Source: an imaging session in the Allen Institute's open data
# Inhibitory cells of visual cortex stay busy between pictures and quieten when the mouse stops to lick

This mouse hardly stood still. It ran through 88% of the task at an average of 29 cm/s, and about nine tenths of its slow moments came around a lick. In its primary visual cortex, a repeated familiar picture made only a small ripple on a much larger standing level of activity in the inhibitory cells.

That standing level is the subject of this session. It fell in nine cells out of ten when the mouse stopped to drink, by about four times the size of the ripple. In the upper layers it stayed low for seconds, even as the mouse sprinted off again. It also depended on which picture was being shown, and it kept that dependence while the screen was blank.

## The circuit and the experiment

Cortical inhibition comes from several families of cells. From other work, parvalbumin (PV) cells restrain the cell bodies of excitatory neurons, and somatostatin (SST) cells restrain their dendrites. VIP cells mainly inhibit other inhibitory cells, especially SST cells, which inhibit them in return. Layer 1 has its own slowly acting inhibitory cells. A fall in the activity of inhibitory cells therefore need not mean less inhibition at every target.

Here all these families carried the calcium indicator jGCaMP8s, in one four-month-old male. The recording followed 610 cells in a column 400 µm wide, at eight depths from 45 to 308 µm, roughly layer 1 to the bottom of layer 2/3. Activity is given in points, meaning percentage points of fluorescence above a cell's baseline (% ΔF/F).

The mouse watched eight natural pictures from its training set. One picture flashed for a quarter of a second every three quarters of a second, with grey in between, and a lick within 0.75 s of a change of picture earned water. The mouse caught 131 of 225 changes (58%) and licked at 7 of 33 sham changes (21%). Occasionally a flash was left out. Responses began within about 50 ms of picture onset. The tissue brightened markedly late in the session, and the neural results below come from the first 50 minutes of the hour-long task unless stated.

The omitted flashes sort the cells into three working kinds. During an omission, 423 **ramp cells** (69%) grew more active, 65 **picture cells** (11%) grew less active, and 122 **steady cells** (20%) showed no reliable change. These are divisions of a continuum, and the molecular family of each cell is unknown.

## 1. Nearly the whole population drops when the mouse stops to lick

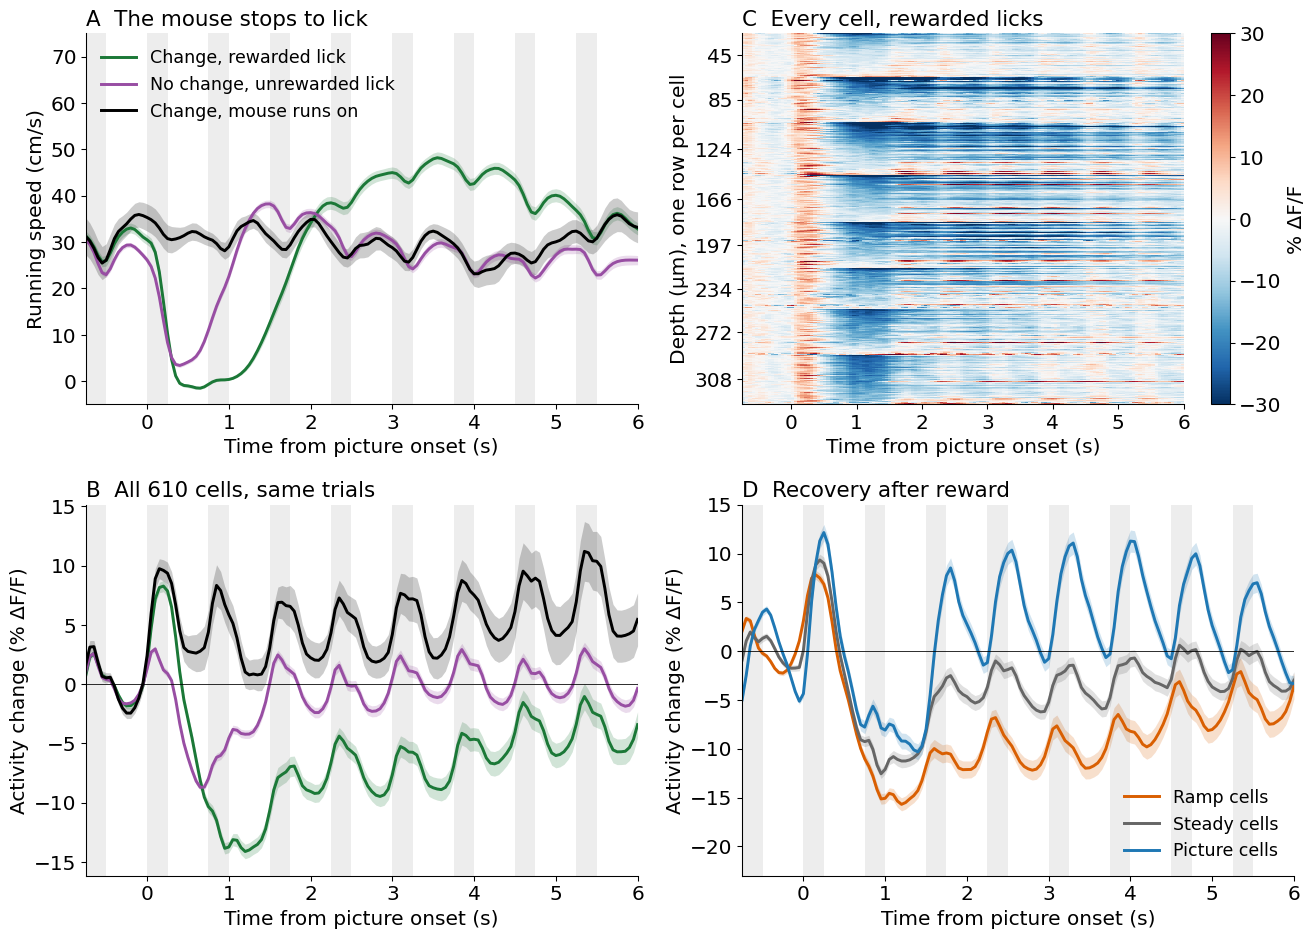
On a successful trial the mouse braked first. Its speed had halved about 0.2 s after the new picture appeared, and its first lick came at 0.5 s (panel A; grey bars mark the flash times). The cells answered the picture briefly and then sank, reaching a low at about 1.1 s (B). Over 115 rewarded trials they fell by an average of 13 points, whereas the ripple at a repeated picture was 3.3. In all, 545 cells fell reliably and only 11 rose. The drop appeared at every depth (C) and on 97% of trials. The flash that arrived during drinking evoked almost nothing, even in picture cells (D).

Water was not required. Unrewarded licks at an unchanged picture brought a drop a little over half as deep, in much the same cells (correlation across cells 0.77). The new picture was not sufficient either: on 19 missed changes where the mouse ran on, activity rose by about 4 points. Longer stops brought deeper drops, from 3 points for unrewarded stops under 0.3 s to 8 points for those of 0.6 to 1 s.

The likely mechanism is withdrawal of the drive that accompanies running, which is known to raise the activity of VIP, SST and PV cells alike during visual stimulation (eLife 2016, PMC5030095). Two results say that this is incomplete. The 23 stops without a lick gave about half the drop of similarly long stops with one (3.6 against 6.8 points). And 67 mostly brief stops in front of a plain grey screen, most of them after the task, gave no drop on average. Even the 12 that included a lick gave little. The drop thus seems to depend on the task or its pictures as well as on speed.

A shift of focus is an unlikely full explanation. It should brighten some cells and dim others, yet raw fluorescence fell in all but one. The surrounding mesh of inhibitory fibres, the neuropil, also dimmed by 11%, but three quarters of cells still fell with its glow entirely discounted. Cells and neuropil dimmed in the same proportion, however, so an optical contribution remains possible, as does narrowing of the eyes during licking.

## 2. After a reward, the upper layers stay low while the mouse sprints

The mouse was back at full speed two seconds after a rewarded change. The deepest cells kept pace with it and had recovered halfway by 1.8 s. Cells in the upper 200 µm needed 4.6 s.

Between 3 and 4.5 s after the change, the mouse had finished licking and was running at 47 cm/s, well above the 31 cm/s before the trial. Running should have excited the ramp cells, yet they sat 9.6 points below their earlier level. After a missed change or an unrewarded lick they were by then within about a point of it. Hits and misses involved different pictures, and allowing for this narrows the gap between them to about 5 points. Picture cells stood about 6 to 7 points higher after a change, whether it was rewarded or not. A sluggish indicator is unlikely to explain the ramp cells' slow return, since the same cells can gain or lose about 15 points within a second.

This is unexpected if many ramp cells are VIP cells. Reward excites most VIP cells across the cortex of mice learning an auditory task (Szadai and colleagues, eLife 2022, PMC9683790). Here reward was followed by a lasting depression. My guess is that these cells carry readiness for the next opportunity, which is lowest just after a reward, when this mouse almost never licked. A slow recovery from a long stop is also possible, because rewarded stops lasted 1.2 s and unrewarded ones 0.5 s.

## 3. Upper-layer cells climb whenever the screen is blank

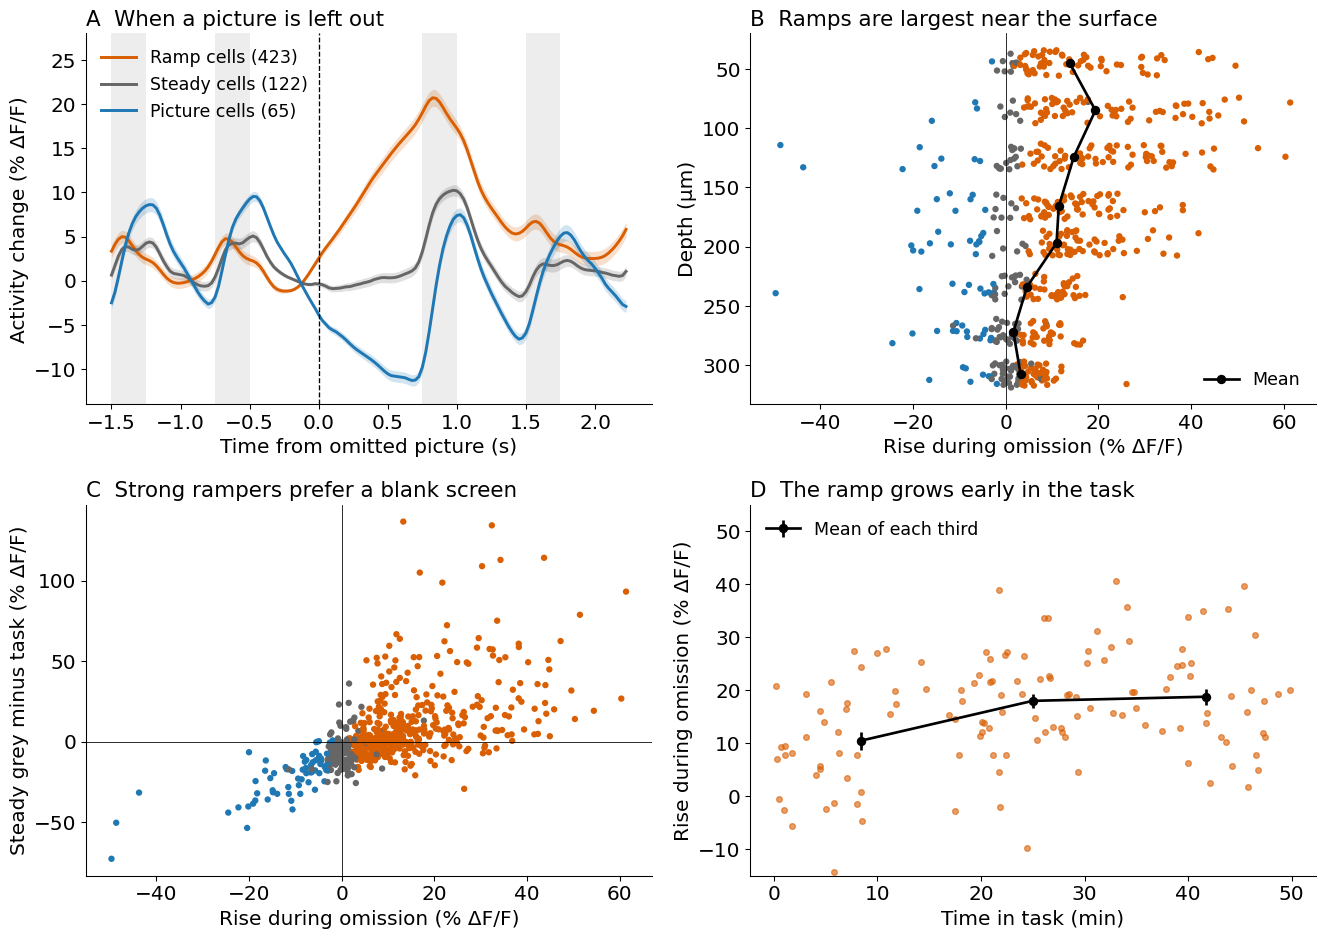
Ramp cells began to climb about 0.2 s after each picture vanished, and the next picture cut the climb short. Their share of the ripple is therefore not simply a response: they rose 2.6 points across a repeated flash, but 6.3 over the same interval without it. When the picture was left out they carried on, gaining 16 points on average (A). Nothing marked the moment at which it was due: the slope was 22 points per second just before and 21 just after. The ramp was smaller but still present, at 10 points, on omissions during which running speed barely changed.

The ramp belonged mainly to the top 200 µm (B). There 80% of cells ramped, and the average cell gained 14 points. At 272 and 308 µm, 47% ramped and the average gain was only 2.5 points. With the entire neuropil signal discounted, the fractions were 72% and 31%. The neuropil itself ramped, and the decline of most picture cells shows only once its glow is subtracted.

The cells that ramped most were also those that preferred the long grey screen before the task, when no flash was imminent (C; rank correlation 0.67). Of the 119 cells that gained over 20 points, 85% were more active on that blank screen than during the early task. Of the picture cells, 97% were less active.

Ramps between familiar pictures are a known property of VIP cells (Garrett and colleagues, eLife 2020, PMC7043888), and electrical recordings likewise find no break at the omitted flash (Science Advances 2025, PMC12094227). This session adds how widespread the behaviour is among unselected inhibitory cells. It included 88% of those at 45 µm (67% with all neuropil discounted), in layer 1, where VIP cells are a minority. The simplest mechanism is release: each picture suppresses these cells, and they then drift back towards their blank-screen level. Picture cells could be the SST cells that supply the suppression, but that identity is a guess.

## 4. The ramp grows within the hour

The ramp was 10.5 points in the first third of the 50 minutes, 18.0 in the second and 18.8 in the last (panel D above). It grew in 91% of ramp cells, while cells kept their relative standing (correlation 0.88 between the first and last thirds). Over the same period the flash response of picture cells shrank from 8.4 to 5.8 points. A change in optical gain would have moved both the same way. The growth also held after allowing for speed, picture and recent rewards.

The mouse caught 48%, 70% and then 80% of changes, but it braked for nearly nine in ten throughout. What improved was how promptly and readily it licked. In the final ten minutes the hit rate fell to 33% and the ramp stayed large, so a link to performance is doubtful. One guess is that picture cells habituate and hold the ramp cells down less firmly. Their response rebounded to about 8 points in those last minutes, however, when brightening inflated both measures.

## 5. Each picture sets a level of activity that outlasts it

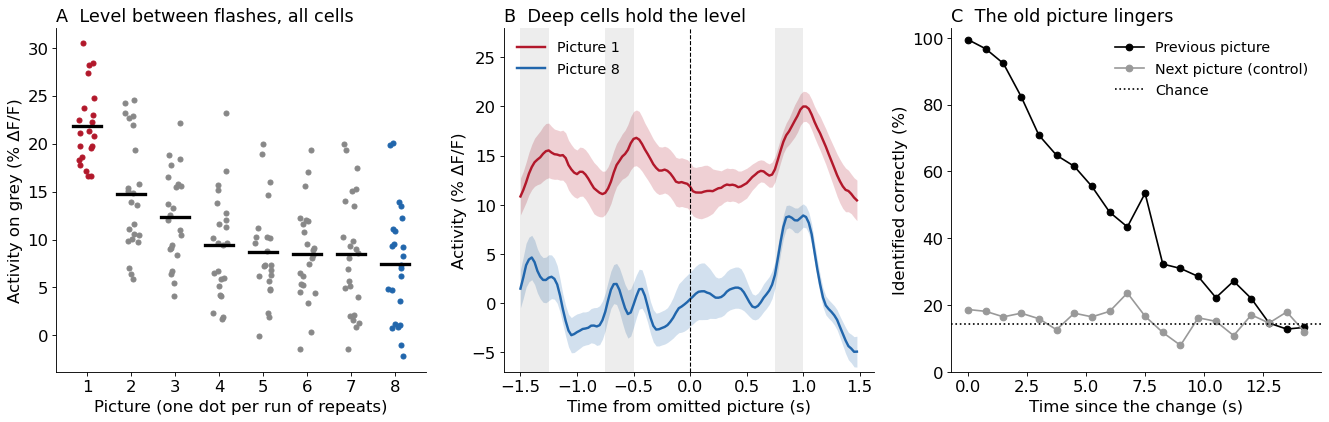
The grey between flashes was always the same, but the cells' activity during it was not. With one picture the population sat at 21.8 points, and with another at 7.5 (A; pictures are numbered by this level). That gap is four times the average ripple. Picture identity explained 41% of the variation in level between runs of repeats, and 37% after allowing for running, licking, reward and time. Much of this was due to picture 1; among the other seven the share was 16%. The mouse ran at nearly the same speed for the two extreme pictures, 37 and 35 cm/s.

The level on grey depended on the picture in 95% of cells, whereas the size of the jump at each flash did so in 60%. The cells also tended to agree, with 55% at their highest for picture 1. Oddly, that picture came with the smallest jump of the eight, 1.8 points against up to 5.4.

This level was more than the fading glow of the last flash. In the deepest cells, pictures 1 and 8 were still about 13 points apart at the end of an omission, with no sign of converging (B). The same cells lost that much within a second when the mouse stopped. More than a second after a picture had vanished, the population identified it on 87% of held-out omissions, against a chance rate of 12.5%. Ramp cells alone reached 77%. This contrasts with a report that the omission response of VIP cells carries no picture identity (iScience 2025, PMC11787536), although here the information may lie in the level from which the ramp starts.

Preferences were stable. A cell's profile of levels across the eight pictures correlated at a median of 0.85 between the first and second halves, close to the 0.89 between interleaved runs. The profile of flash jumps was noisier but drifted little more (0.54 and 0.63).

After a change, the old picture faded slowly (C). The population still identified it on 92% of trials at 1.5 s, 71% at 3 s and 48% at 6 s, nearing chance (14%) after about 12 s. In the first seconds the remnant was a weak copy of the old pattern, carried best by ramp cells. It affected the jumps at only the first two flashes. Lingering calcium could explain much of this slow tail, so it is not evidence of a memory that the mouse uses.

My guess for the picture-specific level is local adaptation. If a picture is dark or featureless in the patch of the visual field that this column serves, the return to grey may itself act as a sustained stimulus. Picture-dependent pupil size could also contribute. Neither the pictures nor the pupil were available to test this.

## 6. The cells register a change even when the mouse runs past it

Activity rose by 8.7 points at a changed picture against 3.3 at a repeat, and 78% of cells responded reliably more. In the first quarter of a second, hits and misses were indistinguishable, at 8.6 and 8.8 points. The population separated changes from repeats with a score of 0.90 on hits and 0.91 on misses, where 0.5 is chance and 1 is perfect.

Most misses had not gone unnoticed, however. The mouse stopped on 40 of 62, and on 24 of those it licked too late. The telling misses are those it ran straight through, about two thirds of which were changes to picture 2. It caught that picture only 24% of the time, against 50 to 75% for the others. Yet these ignored changes raised the cells by a full 10 points, whereas repeats that drew a mistaken lick gave only the usual 3. The mouse's errors may therefore arise beyond this stage.

Much of the change response may be relief from adaptation. In steady cells, an unchanged picture that followed an omission evoked 8.7 points, compared with 3.9 for an ordinary repeat and 10.2 for a true change. One skipped flash thus restored most of their response, as recovering synapses would. Picture cells recovered too, but ramp cells, already high, showed no such gain. The mouse licked at 35% of pictures that followed an omission, 11% of ordinary repeats and 4% of the omissions themselves.

## 7. Small local groups fluctuate together

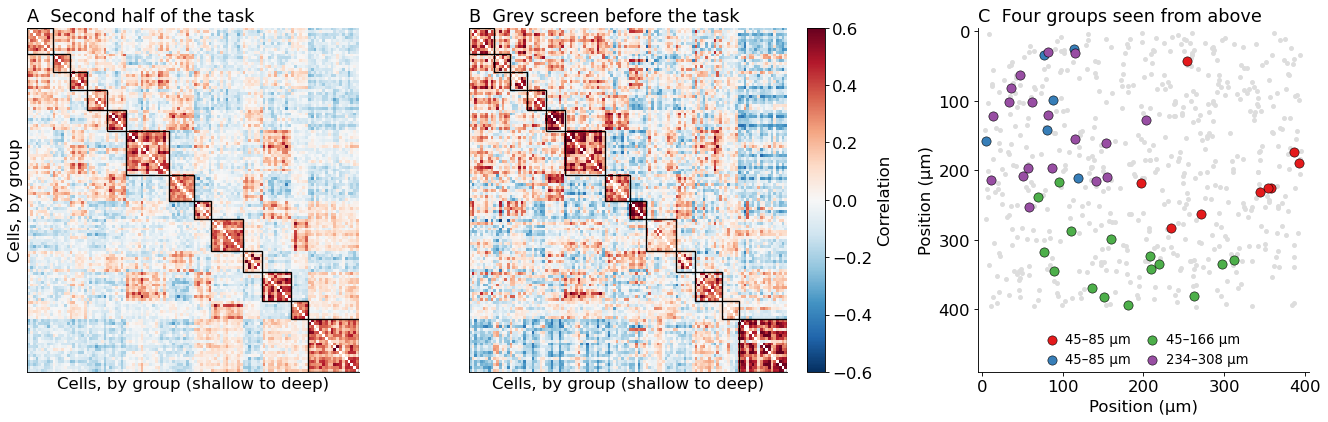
Even with picture and measured behaviour accounted for, the cells waxed and waned together over seconds. One common fluctuation, plausibly arousal, carried 21% of the remaining variance, against 1% by chance. Pairs of ramp cells correlated at 0.21, but ramp cells and picture cells at only 0.03. The extremes opposed each other: the pooled activity of the strongest ramp cells and that of the 25 strongest picture cells correlated at −0.47. Mutual inhibition would produce such a see-saw, although it shows only after the shared neuropil glow is subtracted.

Beneath the common fluctuation lay 13 groups of 6 to 18 cells, 117 cells in all; a looser criterion gives more. Groups identified in the first half of the task held together in the second (A), with a correlation of 0.30 between members against 0.04 for similarly close non-members. They were already present on the grey screen before the task (B; 0.32), except that the two groups of picture cells were only weakly coupled there.

Members lay 127 µm apart on average, compared with 204 µm for any two cells, and mostly at the same or neighbouring depths (C). They were not duplicate views of one cell, because members over 50 µm apart and at different depths correlated just as well. Discounting the local neuropil lowered the figures to 0.19 and 0.01 but preserved the contrast.

Even neighbouring ramp cells can thus belong to different groups. Inhibitory cells of one type are often electrically coupled, including those in layer 1 (Nature Communications 2016, PMC4987578). These groups may be local patches of single cell types, bound by such coupling or by shared input.

## What remains open

Cells were a median of 47% brighter on the grey screen after the task than on the one before it. The increase ran from 11% at the shallowest depth to 72% at the deepest, although the focus moved by no more than about 5 µm. All three kinds of cells brightened similarly, which suggests an optical or tissue-wide cause. The brightening also coincided with the mouse's loss of interest, so a real change of state cannot be excluded.

All of this comes from one column in one mouse, whose habit of running tied licking closely to stopping. Excitatory cells were not recorded. Whether the drop at each lick frees them from inhibition, or simply follows a fall in their own firing, is the main question this session leaves.

